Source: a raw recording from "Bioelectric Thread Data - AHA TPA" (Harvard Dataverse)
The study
The authors make threads of Matrigel-coated fibrin seeded with human iPSC-derived cardiomyocytes (WTC-GCaMP6f line) plus, in the study's protocol, 5% human cardiac fibroblasts. The threads are meant to carry excitation between pieces of heart tissue. Fabrication conditions, including cell density, cell purity and maturation protocol, are compared.

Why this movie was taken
It is one of several microscope videos of threads in culture, with purified or unpurified cardiomyocytes and at different days. This one shows a thread seeded with purified cardiomyocytes, day 3 after seeding. Single panel, brightfield converted to grey, so no marker or calcium signal is shown. No stimulation is recorded; whether a contraction blocker was used is not recorded. Filmed through a microscope with a consumer camera at 29.97 frames/s: 196 frames, 33.4 ms apart, 0-6.51 s, the whole recording. Shrunk from 1920x1080 to 640x360, with one fixed contrast and gamma 0.7. Scale is unknown and magnification differs between movies. Shifts of the whole field may be stage or camera shake. The recording was not selected for its content and may be uneventful.

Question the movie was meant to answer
What does a thread of purified cardiomyocytes look like three days after seeding, and does any part of it move without recorded stimulation?

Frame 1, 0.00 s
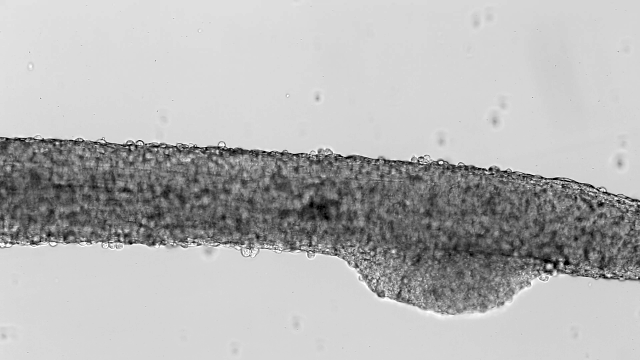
Human iPSC-derived cardiomyocytes have settled on a Matrigel-coated fibrin thread, which gives them an adhesive, elongated surface on which to become a strip of heart tissue. Cells like these usually beat unprompted in culture: with little inward-rectifier potassium current to hold them at rest, pacemaker current and calcium released from internal stores bring them to threshold, and calcium entry then triggers sarcomere shortening. Once gap junctions join neighbours, one cell's action potential can excite the next, the property a conducting thread needs. Fibroblasts, if added here as in the study's protocol, would supply and remodel matrix, but brightfield cannot tell them apart.

At day 3 the cells appear to form a dense, nearly continuous coat, since the thread is mottled and absorbs or scatters light along its whole visible length. Flattened cells line both margins, while scattered round, refractile ones protrude, probably weakly attached or dying. On one flank cells have gathered into a granular, smooth-bordered lobe, probably an aggregate that adhered as a clump or compacted after seeding. Faint lines along the axis may be fibrin or elongated cells.

One still cannot show contraction or coupling. The coming seconds test whether the coat, or the lobe alone, shortens rhythmically without recorded stimulation.

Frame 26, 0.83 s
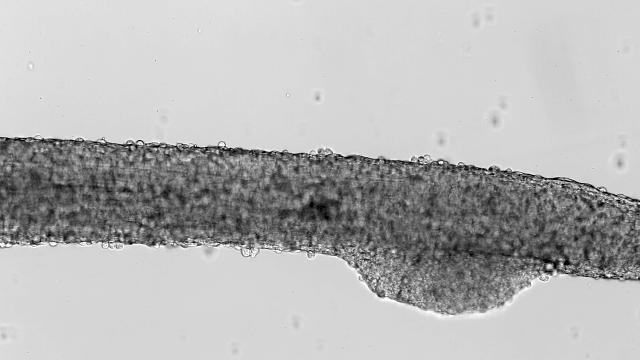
The cardiomyocytes produce no visible contraction in this first 0.83 s. The lobe keeps its outline, the refractile cells at its junction with the thread stay in place, and neither thread margin bends or draws inward, so neither the coat nor the lobe shows a coordinated twitch.

This does not yet mean the cells are electrically silent. In other cultures, human iPSC-derived cardiomyocytes often beat around once every one to two seconds, so the interval could fall within a diastolic pause, when pacemaker current is still drifting the membrane toward threshold. Alternatively, a few cells may fire and shorten too weakly, or too far out of step, to deform the fibrin they are attached to. Three days after seeding, sarcomeres and gap junctions disrupted by dissociation may still be rebuilding, and a contraction blocker would also hide electrical activity. Without a calcium signal, brightfield cannot separate these possibilities.

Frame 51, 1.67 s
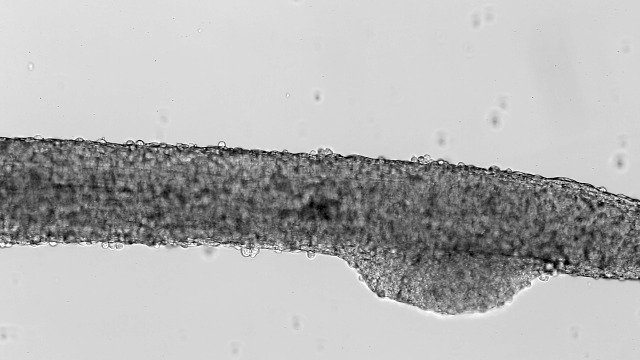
The cardiomyocytes again produce no visible contraction, extending the quiet period to about 1.7 s. The lobe's free border, the refractile cells where it joins the thread and the flattened cells along the opposite margin all hold their positions. The mottled coat shows no shortening that appears and then relaxes.

A coordinated beat at one per second or faster should have appeared by now if it was strong enough to deform the thread, so that explanation has weakened. Slower pacing remains possible, since many human iPSC-derived cardiomyocyte cultures pause for two seconds or more between beats. The cells could also be firing without measurable shortening, because sarcomeres are still reassembling, the fibrin core resists their small force, or contraction is blocked. The lobe's stillness is informative: its free border is probably less constrained by the fibrin than the coat, so a synchronous twitch there should be easier to see.

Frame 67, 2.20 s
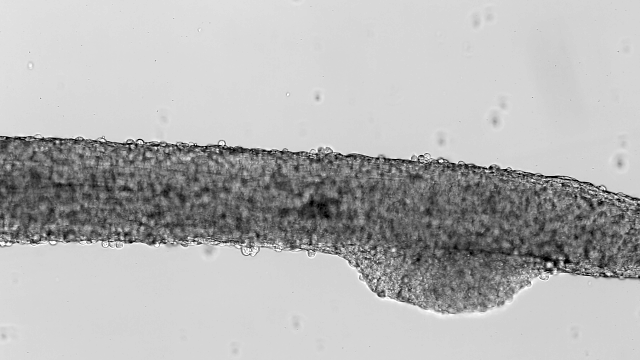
The thread begins its first visible movement at the end of this interval, after about 2 s of quiet. It leaves rest at about 2.05-2.10 s, and by 2.20 s both margins and their attached round cells have shifted together by about 1% of the thread's width toward the flank opposite the lobe. The lobe follows but covers only about three quarters of that distance. Several in-focus particles in the medium have started to move the same way by roughly half as much, while blurred specks, perhaps in the optics, stay put. The refractile cells at the lobe junction also change in appearance, consistent with a slight change in depth.

One explanation is that coupled cardiomyocytes have fired after a long diastolic pause, and calcium-triggered sarcomere shortening is pulling on the fibrin. That would favour slow pacing over blocked contraction. The coat shows no shortening along its axis, so the pull could originate outside the field. Unequal movement of thread, lobe and particles is not what a simple camera or stage shift would give, but moving medium could carry a suspended thread and the particles around it. A twitch therefore needs confirmation: it should peak, relax and then recur.

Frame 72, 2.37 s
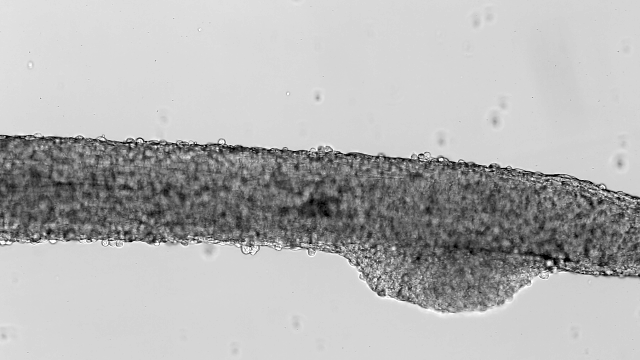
The thread keeps moving toward the flank opposite the lobe, so if cardiomyocytes are pulling it, their force is still rising. The displacement grows from about 1% of the thread's width at 2.20 s to about 2.7% at 2.37 s, at a nearly constant rate and with no plateau yet.

The rise has already lasted about 0.3 s. That is long for one synchronous twitch in a lightly loaded cell, but cells firing in sequence through immature gap junctions, or fibrin dragging against the medium, could stretch it out. The margins move together and the thread keeps its width, so the fibrin core is being bent or tugged rather than squeezed. Unequal pull along the coat could do this, as could contraction beyond the field.

The lobe trails behind, having moved about 2%, so it is carried along imperfectly, as if it lags or the thread rolls slightly about its axis. In-focus particles in the medium move only about 1-1.5%, and one blurred particle does not move at all. A rigid shift of the sample under the camera would move them all alike. Fluid flow around the thread, either causing its movement or caused by it, remains possible. Relaxation has not begun.

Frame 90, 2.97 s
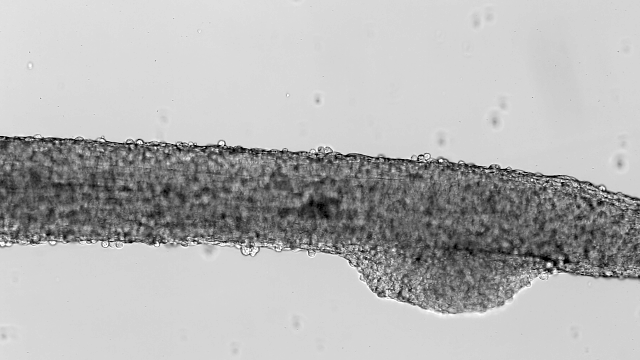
The thread reaches its furthest point and turns back, so if cardiomyocytes were pulling it, their force on this side has begun to fall. Displacement peaks at about 3.6% of the thread's width at 2.57 s, roughly 0.5 s after onset. It eases slowly until about 2.80 s and then faster, leaving only about 1.3% by 2.97 s.

Relaxation would fit the turn: SERCA and the sodium-calcium exchanger lower cytosolic calcium, cross-bridges detach, and bent fibrin recoils. However, recoil in a viscous medium should be fastest at first and slow as the load fades, whereas this return speeds up. A second pull toward the lobe's flank may therefore be adding to it, from cells activated later or lying beyond the field, or the medium itself may be moving.

The lobe's free border went only about two thirds as far as the margin nearest it on the opposite flank, and the lobe's fine texture sharpens. The lobe therefore lags the thread and shifts in depth, which suggests a slight roll about the thread's axis more than shortening of the lobe itself. One particle in the medium that took no part in the outward swing now moves with the return, so thread and sample are not simply shifting under the camera.

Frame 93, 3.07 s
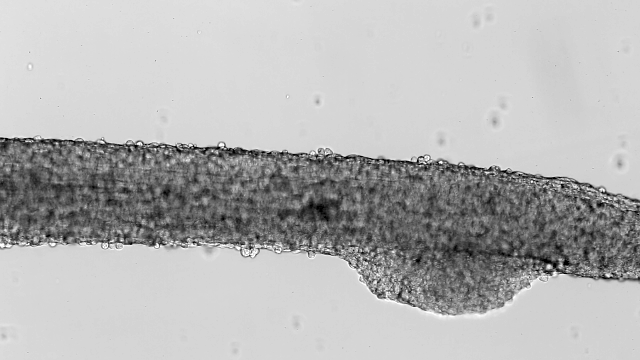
The thread swings back through its resting position, and it is speeding up rather than settling, so passive relaxation of the cardiomyocytes no longer explains the motion well. It covers the last 1.3% of its width between 2.97 and 3.07 s and crosses its starting point at about 3.04-3.07 s, at roughly 20% of its width per second, faster than on the way out. The stretch farthest from the lobe crosses slightly ahead of the stretch beside it.

Elastic fibrin released from a twitch would push the thread only as far as rest and would slow on arrival, since so thin a thread in liquid should carry little momentum. A fast arrival instead needs a force directed toward the lobe's flank. Cells elsewhere on the thread contracting after the first group could supply it, and a small lag between stretches fits either a spreading pull or a swing about a distant anchor. A surge of medium could do the same.

Along the visible coat, cells keep their axial spacing to within about 0.1%, and thread width is only about 1% greater than at rest, which a change in depth could explain. The pull is therefore not visibly generated here.

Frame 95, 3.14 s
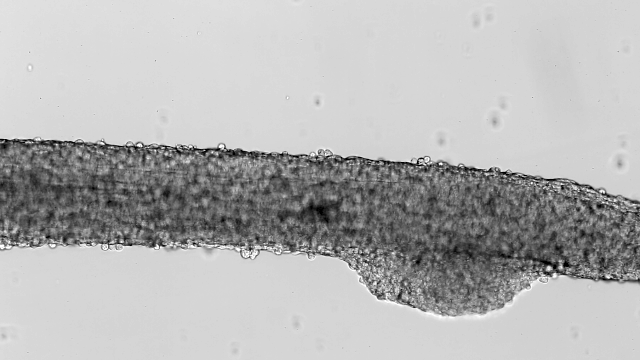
The thread passes beyond its resting position toward the lobe's flank, so the cardiomyocytes and fibrin are not simply unloading. By 3.14 s it lies about 1.6% of its width past where it began, having moved at an almost constant speed from 3.07 s without pausing. Both margins, their round cells and the lobe all take part, and in-focus particles in the medium travel the same way.

Overshoot is the informative part. Relaxing cross-bridges can only let the fibrin return to rest, and drag in the medium should damp any bounce. An active pull in the new direction is one answer: a second group of cells, perhaps beyond the field, may be shortening as the first lets go, as expected if excitation spreads slowly along a poorly coupled thread. Moving medium or a disturbed mount is the other, and the drifting particles fit a thread that drags fluid with it as well as fluid that drags the thread.

The coat shows no measurable axial shortening and the thread's width stays within about 1% of its resting value, so no contraction can be placed in the visible segment. One-way drift is now unlikely, because the direction has reversed.

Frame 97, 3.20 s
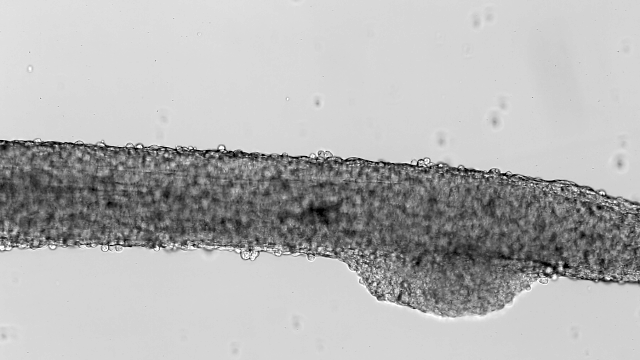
The thread continues past rest toward the lobe's flank, as if a force in that direction is still acting on it. By 3.20 s it lies about 3% of its width beyond its starting position, nearly as far as it had swung the other way, and its speed has hardly changed since 3.07 s. The margins, attached round cells and lobe travel nearly equal distances in this interval.

Elastic recoil after a twitch cannot account for this, because it would have ended at rest. If cardiomyocytes are responsible, the larger pull may be only now developing, with the first swing produced by cells that fired earlier or on the other side of a bend. A thread held at distant anchors could convert shortening anywhere along its length into sideways motion here. Fluid or mount movement could also drive a two-way swing.

Particles beside the thread move in the same direction by broadly similar amounts, so thread and nearby medium now travel together. That does not show which one drives the other. Neither the coat nor the lobe shortens visibly on its own.

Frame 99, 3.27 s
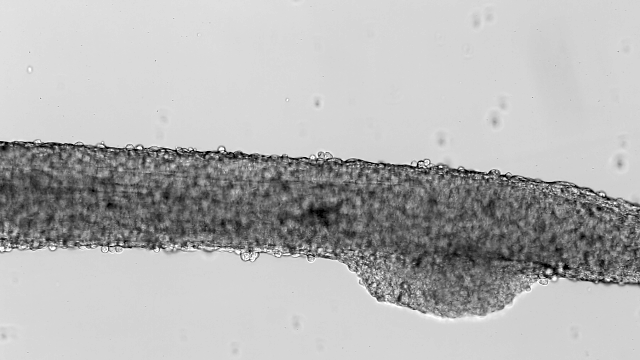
The thread moves further beyond rest toward the lobe's flank, reaching about 4.2% of its width by 3.27 s, about 1.2 s after the movement began. This second swing now exceeds the first, so whichever force drives it is the stronger of the two. Its speed is starting to fall slightly, which would fit a contraction nearing its peak or a surge of medium losing strength.

The round cells on both margins move sideways and keep their spacing along the axis to within about 0.1%. The visible coat therefore shows neither sarcomere shortening nor re-lengthening that can be measured. Bending or tugging of the whole thread is a better description, with cells beyond the field the likeliest source if the cause is muscular.

The lobe has started to lag again, covering less distance than the adjacent coat. In both directions it moves less than the thread, as expected if it sits off the thread's axis and the thread rolls a little while swinging. A local contraction of the lobe alone would not need to mirror the thread so closely.

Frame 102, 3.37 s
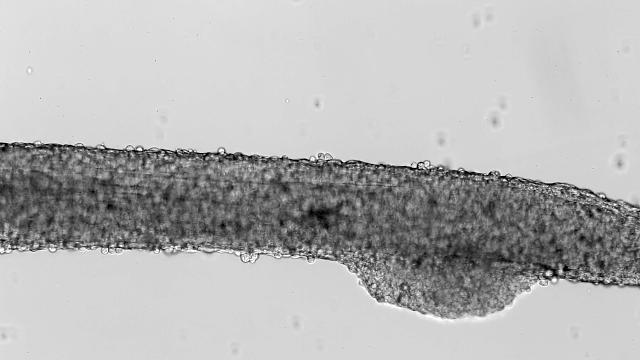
The thread keeps swinging toward the lobe's flank but is slowing, and lies about 5.7% of its width beyond rest at 3.37 s. If cardiomyocytes supply the pull, they are probably approaching peak force against the stretched or bent fibrin. A fluid surge meeting the thread's stiffness would slow it in the same way.

The coat's cell pattern looks different from that at rest: fine axial lines stand out near the margin opposite the lobe and the mottling changes, although the margins themselves still match. The thread has therefore probably rolled slightly or moved in depth, bringing another layer of cells or fibrin into focus. The lobe's free border trails, at about 4% beyond rest, which fits a roll that foreshortens a lobe lying off the axis.

Thread width differs from rest by less than 1%, too little to be read as contraction when focus is changing. In-focus particles in the medium have also moved 4-7% the same way. They took much smaller and more variable shares of the first swing, so the sample is not shifting as a rigid whole. Fluid and thread are moving together, and brightfield cannot say which one leads.

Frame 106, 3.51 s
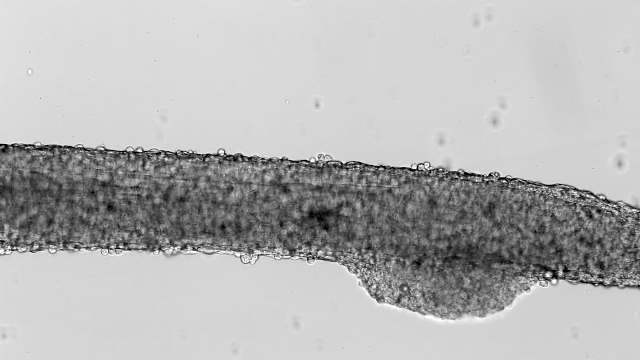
The thread reaches what appears to be the end of its swing toward the lobe's flank, about 7% of its width beyond rest at 3.51 s. That is twice the size of the first, opposite swing and comes about 1.4 s after movement began. Its speed has fallen steadily since 3.27 s, so the driving force and the thread's elastic resistance are probably close to balance.

If this is a heartbeat-like event, the larger and later swing, not the first small one, is probably the main pull. In another thread of the collection, made with unpurified cells at day 5, repeated beats also start with a small swing one way and follow with a large one the other way, taking about 1 s to peak. A slow rise of this kind could reflect staggered firing along a poorly coupled coat, with viscous drag smoothing it.

The round cells and both margins move by similar amounts, so the thread keeps its width. The lobe covers only about 5-5.5% and its internal texture changes with that of the coat, as expected for a slight roll or depth change. No local shortening is visible in the coat or the lobe, and a fluid or mount disturbance remains possible.

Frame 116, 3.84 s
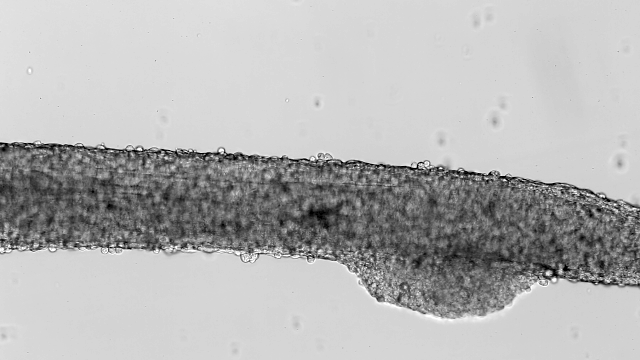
The thread pauses at full displacement from about 3.50 to 3.60 s and then starts back toward its resting position, as expected if the pull has peaked and is beginning to decline. By 3.84 s it has recovered from about 7% to 5.5% of its width beyond rest. This direction matches the first swing, but the thread is still on the lobe's side of rest, so it is a return and not a second contraction.

In cardiomyocytes, relaxation follows as SERCA and the sodium-calcium exchanger lower cytosolic calcium and cross-bridges let go. Stored elastic strain in the fibrin would then draw the thread back through the viscous medium. Recoil from a fluid or mount disturbance would look much the same, because it depends on the same fibrin and drag.

Round cells on both margins and the dark patch in the coat move together, the thread's width is unchanged, and the lobe moves slightly less than the rest. In-focus particles near the thread also retreat at nearly the same rate. Thread and medium are still coupled, and nothing in the visible coat shows sarcomeres lengthening again.

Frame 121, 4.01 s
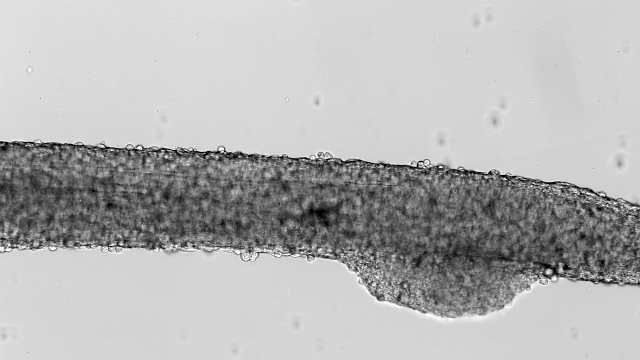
The thread continues its return toward rest, now about 4.3% of its width beyond the starting position, which fits relaxation of whatever force pulled it to the lobe's flank. It covers about 1.2% of its width between 3.84 and 4.01 s at a fairly steady pace, with no sign of stopping.

The pace is about a third of the fastest speed on the way out. If cardiomyocytes drove the swing, this asymmetry is familiar: activation can be rapid once calcium is released, whereas relaxation waits on calcium uptake and cross-bridge detachment, processes that are slow in immature human iPSC-derived cells. Fibrin recoiling passively against the medium could also be slower than an active pull, even after force has gone.

Round cells on both margins, the dark patch in the coat and the lobe all move in the same direction, the lobe a little less. Particles in the medium keep step. The visible coat neither lengthens nor widens measurably, so the return, like the swing, is a displacement of the whole segment. Its cause may lie beyond the field.

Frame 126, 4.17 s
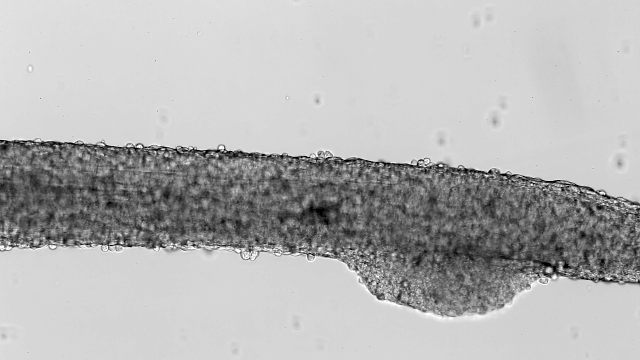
The thread is still relaxing toward its resting position and is about 3% of its width from it at 4.17 s. It has now lost more than half of its peak displacement, the halfway point having come at about 4.1 s, roughly half a second after the return began. Round cells on both margins, the dark patch and the lobe share the motion.

A half-time of this order is long for a single lightly loaded cardiomyocyte but plausible for a thread. Residual calcium in some cells could keep cross-bridges attached, staggered firing would spread their release, and viscoelastic fibrin would recoil against drag. In the unpurified day-5 thread of this collection, repeated beats likewise take about 2 s to recoil, so a slow return does not by itself argue against a beat. Nor does it prove one, since a thread pushed by moving medium would recoil through the same fibrin.

The coat's original mottling is reappearing as the thread nears rest, which suggests that a roll or depth change is being undone too. Thread width stays within 1% of rest, and there is no local shortening or new fast movement.

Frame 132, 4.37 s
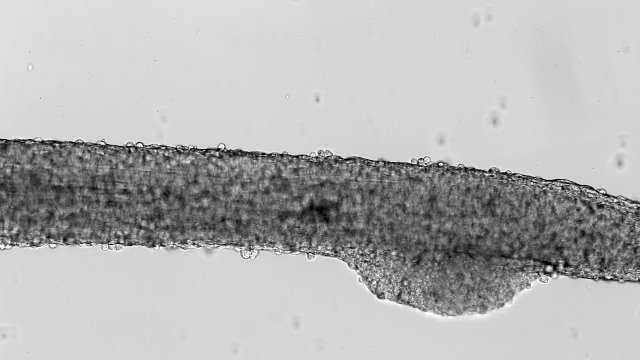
The thread goes on relaxing toward rest and begins to slow, from about 3% of its width away at 4.17 s to 1.9% at 4.37 s. The steady return is giving way to a decelerating one, as expected for elastic fibrin settling in a viscous medium once little active force remains.

For the cardiomyocytes, this would be the stage at which most calcium has been pumped back into stores or out of the cells and few cross-bridges still bear load. Brightfield cannot separate that from purely passive recoil. Either way, the thread's own elasticity appears to be bringing it home, which means the fibrin core stored strain during the swing and was not permanently deformed.

All parts now move by nearly equal amounts: the margins, the coat and the lobe agree to within about 0.2% of the thread's width. The lobe's earlier lag has almost disappeared, so the roll or depth change that accompanied the large swing is nearly undone. Round cells keep their axial spacing and no second pull has begun.

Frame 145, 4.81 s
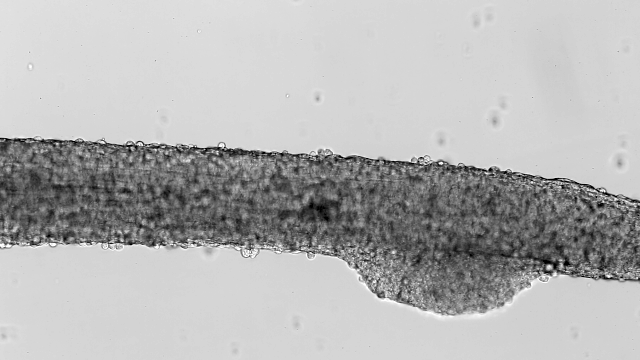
The thread has almost finished returning, with about 0.8% of its width left to recover at 4.81 s, and the cardiomyocytes start no new contraction. The movement slows smoothly over the interval. From the peak near 3.5 s it follows roughly the course expected of viscoelastic recoil, with a time constant of around half a second towards the end.

This is the tail of the one excursion that began at about 2.05 s: a small swing away from the lobe's flank, a larger one toward it, and a slow return. Action potentials in human iPSC-derived cardiomyocytes usually last a few tenths of a second, so one cell's transient could not fill this time by itself. Sequential firing plus slow fibrin recoil could, and so could recoil from a disturbance of the medium.

Margins, coat and lobe are back in register with one another, and the coat's mottling again resembles that at rest. The coat has neither narrowed nor shortened along its axis. Cells may still be firing too weakly or too asynchronously to move the thread.

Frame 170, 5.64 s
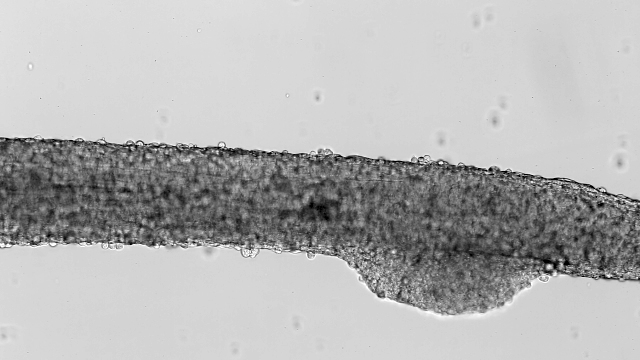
The cardiomyocytes show no new contraction while the thread settles over the last small distance to rest, from about 0.8% of its width at 4.81 s to 0.3% at 5.64 s. Round cells on both margins, the dark patch in the coat and the lobe's border creep back together, too slowly to follow by eye from frame to frame.

Return to almost the same position, with the same cell pattern in the coat, shows that the swing was elastic: no cells detached visibly, the lobe stayed attached, and the fibrin kept its shape. The slow tail is what viscoelastic fibrin should do after active force or an outside push has gone. It is not a sustained contraction, because the thread is approaching its original unforced position instead of being held away from it.

More than 3.5 s have now passed since the movement began, without a second one. Slow or irregular beating remains possible: in the unpurified day-3 and day-5 threads of this collection, beats come about 3 and 3.7 s apart. Firing too weak to bend the fibrin would also escape notice.

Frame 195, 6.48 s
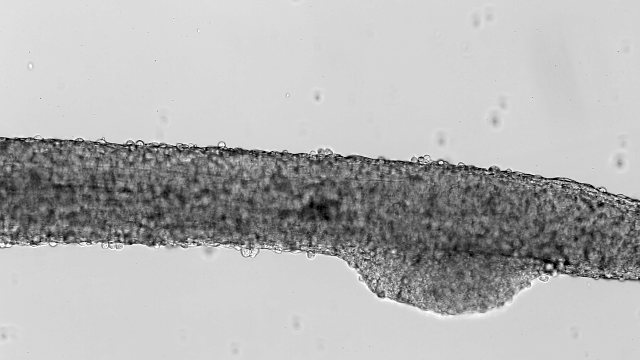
The cardiomyocytes again produce no visible contraction, and through 6.48 s the thread rests within about 0.3% of its width of where it began. Round cells on both margins, the dark patch in the coat and the lobe's border all keep their positions, so the fibrin has recovered its unforced shape.

The thread has made one excursion in the recording, lasting from about 2.05 s to about 5 s, and over 4 s have passed since its onset without another. If it was a beat, spontaneous firing here is slow, about 13 per minute or fewer, or irregular. That is slower than the roughly 50 per minute reported at day 7 for human pluripotent stem cell-derived cardiomyocytes on fibrin microthreads (PMC6004416), where contraction began within seven days of seeding, so little or weak beating on day 3 would not be surprising.

The thread carries a dense, adherent cell coat, but neither coat nor lobe shows rhythmic shortening. The whole segment moved sideways and nearby particles moved with it, so slow beating of cells beyond the field and a disturbance of the medium both remain possible. Weak, unsynchronised or blocked contraction could also hide electrical activity, which only a calcium or voltage signal would reveal.

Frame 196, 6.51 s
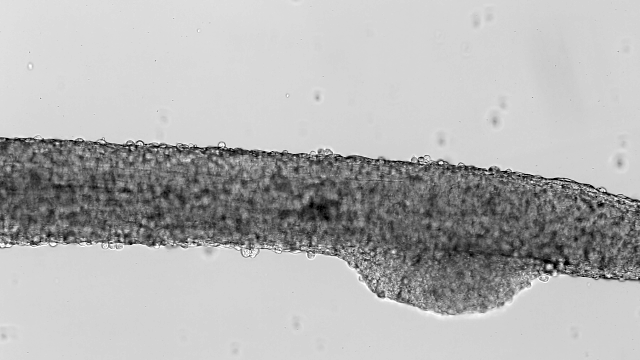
The cardiomyocytes show no contraction in this last frame interval, and the recording ends with the thread at rest. Round cells on both margins, the dark patch in the coat and the lobe's border keep their positions from 6.48 to 6.51 s. Slight differences in the coat's fine texture do not displace any cell and are no larger than flicker between frames.

A single 33 ms interval is only a fraction of a typical twitch, so this stillness adds little beyond extending the rest. A dense coat and an adherent lobe are present on day 3, with one two-way excursion between about 2.05 and 5 s and no repeat. Because the visible thread moved sideways with no measurable axial shortening, even that event cannot be assigned to cells in view. Whether these cells fire electrically, or conduct along the thread, remains untested here.

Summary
Purified cardiomyocytes cover the fibrin thread as a dense coat, with an adherent lobe of cells on one flank. In a working thread, pacemaker depolarisation or a neighbour's current through gap junctions would trigger calcium release and sarcomere shortening, which would strain the fibrin. Here no rhythm appears, but the thread makes one two-way excursion. It is still until about 2.05 s, then swings away from the lobe's flank by about 3.6% of its width, peaking at 2.57 s. It turns, recrosses its starting position at about 3.05 s, and swings twice as far the other way, to about 7% of its width at 3.50 s. From about 3.6 s it recoils, half recovered by 4.1 s and nearly at rest by 5 s, where it stays through 6.51 s.

Passive recoil should stop at rest, so the overshoot needs a second force. Cells firing in sequence, perhaps beyond the field, could supply it. So could moving medium or a disturbed mount. A simple stage or camera shift is unlikely: thread, lobe and in-focus particles move by different amounts in the first swing, and one particle joins only the second.

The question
The movie answers the question partly. The 0.00 s and 6.51 s frames show a day-3 thread with a dense, mottled coat, flattened cells and scattered round cells at its margins, and one lobe. The thread does move without recorded stimulation: compare 0.00, 2.57, 3.51 and 6.51 s. In view it shows no axial shortening above about 0.1% and no width change above about 1%, so the motion cannot be assigned to the visible cells. Other threads in the collection support a slow beat as one reading: unpurified threads at days 3 and 5 move repeatedly, about every 3 and 3.7 s. Cells on the dish stay fixed in the day-3 case, and the day-5 beats have a similar small-then-large swing and slow recoil. The purified day-7 thread also makes a single two-way excursion. Without a repeat here, a beat remains a plausible guess and not a finding. Electrical activity and coupling cannot be judged from brightfield.

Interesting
First, cells have built a one-sided lobe with a smooth free border. It probably began as a clump that attached or compacted, and could act as an extra electrical load or a local pacemaker. It moves less than the thread in both swings, with its free border covering about two thirds of the distance, which suggests that the thread rolls slightly or that the lobe lags. I am confident it is a cell mass, but its origin and function are guesses. Time-lapse from seeding, troponin and vimentin staining, and GCaMP activation maps would test these ideas.

Second, nearby particles travel with the thread and return with it. A beating thread might stir its medium, or moving medium might push the thread. Filming a longer stretch with GCaMP, with and without a contraction blocker, would show which comes first.

Third, fine axial lines near the margin opposite the lobe become clearer during the large swing, from about 3.1 to 3.9 s, while the coat's mottling changes. They could be fibrin bundles guiding cell alignment, or elongated cells, brought into view by a small roll or depth change. Confidence is low. Confocal imaging of labelled fibrin, actin and α-actinin would distinguish them and show whether sarcomeres align along the thread.

